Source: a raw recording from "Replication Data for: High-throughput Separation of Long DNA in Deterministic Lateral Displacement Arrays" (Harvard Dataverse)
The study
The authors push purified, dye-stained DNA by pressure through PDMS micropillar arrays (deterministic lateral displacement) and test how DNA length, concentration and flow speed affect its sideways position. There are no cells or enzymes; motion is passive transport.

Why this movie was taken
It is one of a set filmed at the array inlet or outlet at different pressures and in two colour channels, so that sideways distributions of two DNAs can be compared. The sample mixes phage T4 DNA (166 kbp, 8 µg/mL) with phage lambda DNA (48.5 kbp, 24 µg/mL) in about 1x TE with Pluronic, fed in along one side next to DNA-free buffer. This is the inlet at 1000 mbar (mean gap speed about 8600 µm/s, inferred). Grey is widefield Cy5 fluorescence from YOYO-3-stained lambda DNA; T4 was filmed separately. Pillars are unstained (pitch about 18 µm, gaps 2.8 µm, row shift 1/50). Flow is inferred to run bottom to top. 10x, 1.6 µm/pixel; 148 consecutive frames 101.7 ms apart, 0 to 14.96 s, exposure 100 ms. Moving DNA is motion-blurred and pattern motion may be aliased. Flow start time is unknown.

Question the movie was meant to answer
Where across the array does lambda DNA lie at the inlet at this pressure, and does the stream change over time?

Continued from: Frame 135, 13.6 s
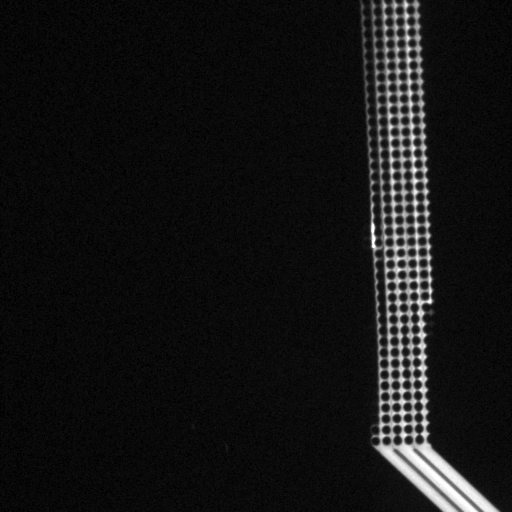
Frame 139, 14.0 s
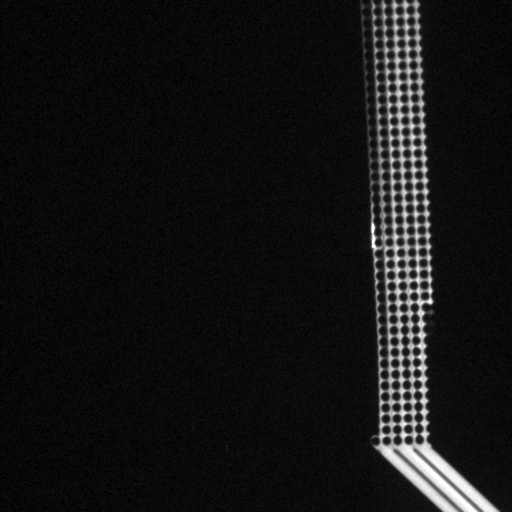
The lambda stream has settled back into its established lanes, which confirms that the spill at the entrance was transient. The second pillar of the buffer-side column loses its faint outline by 13.8 s, while the corner pillar stays ringed at 14.0 s and no new trail runs downstream from it. The sample-buffer boundary has therefore probably returned almost to its usual place, with a little DNA still rounding the corner. A strand held there remains possible, but it is not visibly shedding DNA now.

The edge lane beyond the anchored clump stays about a third to two fifths fuller than usual until 13.9 s, as two dense stretches pass along it. At 14.0 s it drops by almost half, to below its usual level. The surge follows the spill by a few tenths of a second, so the boundary shift may have fed more DNA to the edge; this lane also surges at other times without any spill, so the link is only probable.

The faint spot beside the clump is no longer distinct at 14.0 s, fitting a strand that shows only at times. The clump keeps its anchor and arc. The inner lanes stay filled and the wider buffer dark, so the brief disturbance left no lasting sideways shift.

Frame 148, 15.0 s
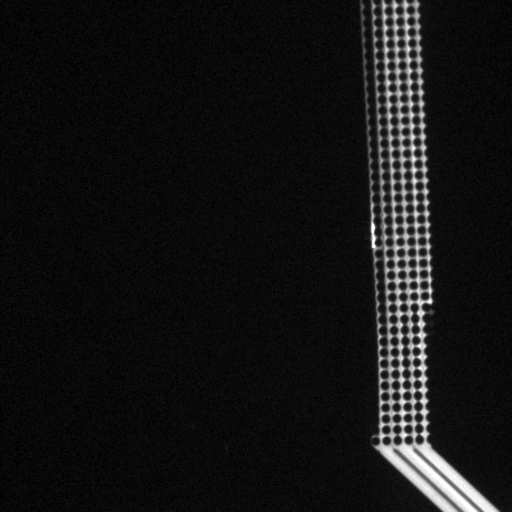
The lambda stream ends the recording in the lanes where it began. Both established band edges hold, the inner lanes stay filled and the wider buffer stays dark. The sparse buffer-side lane beyond the clump is full at 14.1 to 14.2 s, falls to about 40% below its usual level at 14.6 s and recovers by 15.0 s. As it empties, a stretch about a third denser than usual forms in the second lane just beyond the clump and moves downstream at 14.6 to 14.7 s, with a weaker one in the third lane. This repeats the pattern of an edge-lane gap with a dense second lane, so the clump or the flow around it may at times pass DNA from one lane to the other.

The clump's bright segments fill in slightly by 15.0 s around an unchanged anchor and length, so held DNA is still rearranging under drag rather than accumulating now. The ring on the entrance corner pillar fades at 14.3 to 14.5 s and returns, but no new trail runs downstream, so a little DNA probably rounds it without widening the stream.

Over 15 s, then, lambda enters as a stable band four to five columns wide, with brief fluctuations that are strongest downstream and no lasting sideways drift. Whether the array displaces it, or separates it from T4, needs the outlet and the T4 channel.

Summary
Pressure drives YOYO-3-stained lambda DNA from a feed channel into pillar gaps beside DNA-free buffer, and the pillars divide it into lanes. From 0 to 15.0 s the stream holds its lateral position: DNA moves at about 3 mm/s, so the DNA in view is replaced about four times a second, yet the same lanes remain filled. DNA probably caught on the buffer-side edge, present from the start, brightens by about a third at 1.1 to 1.3 s, keeps that gain, and then only rearranges around a fixed anchor.

Brief disturbances cross this pattern. A dense aggregate enters the feed at 3.3 s, creeps along a divider, then runs down the third lane from 3.6 s and is gone by about 4.0 s. At 4.2 to 4.4 s the edge lane beyond the clump loses half its DNA while a dense stretch runs down the second lane. Weaker stretches follow in several lanes, for example the third at 4.9 and 7.7 s and the lane next to outermost at 9.3 s; they first appear among the pillars, not in the feed. At 13.3 to 13.5 s a little DNA spills past the buffer-side corner pillar for about ten rows, gone by 13.6 s. None of these leaves a lasting sideways shift.

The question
Lambda lies in one sharp-edged band, about four to five pillar columns wide at the entrance and fed in beside the buffer, which otherwise stays dark. Its lanes lean toward the buffer with the columns, with the sparsest on that side. The outer edge steps outward about one lane some 13 rows in, at the device boundary, as in other recordings of this inlet. The stream does not change lastingly; frames at 0.0, 6.0, 12.2 and 15.0 s show the same band, and the 13.3 to 13.6 s spill is the clearest exception. The movie answers the inlet question clearly over these 15 s, but not start-up, sorting or separation from T4, which need the outlet and T4 movies.

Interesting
1. The buffer-side lane thins from the entrance onward. Relative to the third lane it falls from about 0.9 to 0.4 before the clump and to 0.2 after 40 rows, while the second lane falls only from 0.8 to 0.6. A 1/50 shift over 40 rows is 0.8 column, so this is close to what DNA following the flow would do, and suggests that much of the lambda is not bumped here. My confidence is moderate to low, because the clump and uneven feed also matter. Small fluorescent beads that follow the flow, filmed at the same inlet, would test this.

2. The clump takes on signal once, early, and then holds a steady level, while the lane beside it stays thin. A fainter bright stretch sits on the same pillars in the T4 recording at this pressure, so it may hold both DNAs or mark a defect. Over the whole movie, dips in the edge lane beyond it tend to be followed 0.1 to 0.2 s later by a denser second lane (correlation about -0.37), which suggests that it sometimes turns DNA aside. I am fairly sure that it is held, less sure of the amount because its brightest parts saturate. Shorter exposures, stopped flow and DNase would test this.

3. Lambda density becomes less steady along the array: lanes vary by about 2 to 5% near the entrance and by 5 to 25% at the end of the view, most in the edge lane, and more strongly in the lambda recording at 3000 mbar. Some dense stretches move at only 0.5 to 2 mm/s, slower than the aggregate. Elastic flow instability is a good candidate. In square pillar arrays lambda DNA at about four times overlap concentration, 400 µg/mL, forms such fluctuations, and they grow with flow rate (PMC10893274). The sample here is more dilute than that overlap, so the clump or aggregates may contribute. I am confident that the unsteadiness grows downstream and less sure why. High-speed imaging of several concentrations, in an array without caught DNA, would separate these causes.

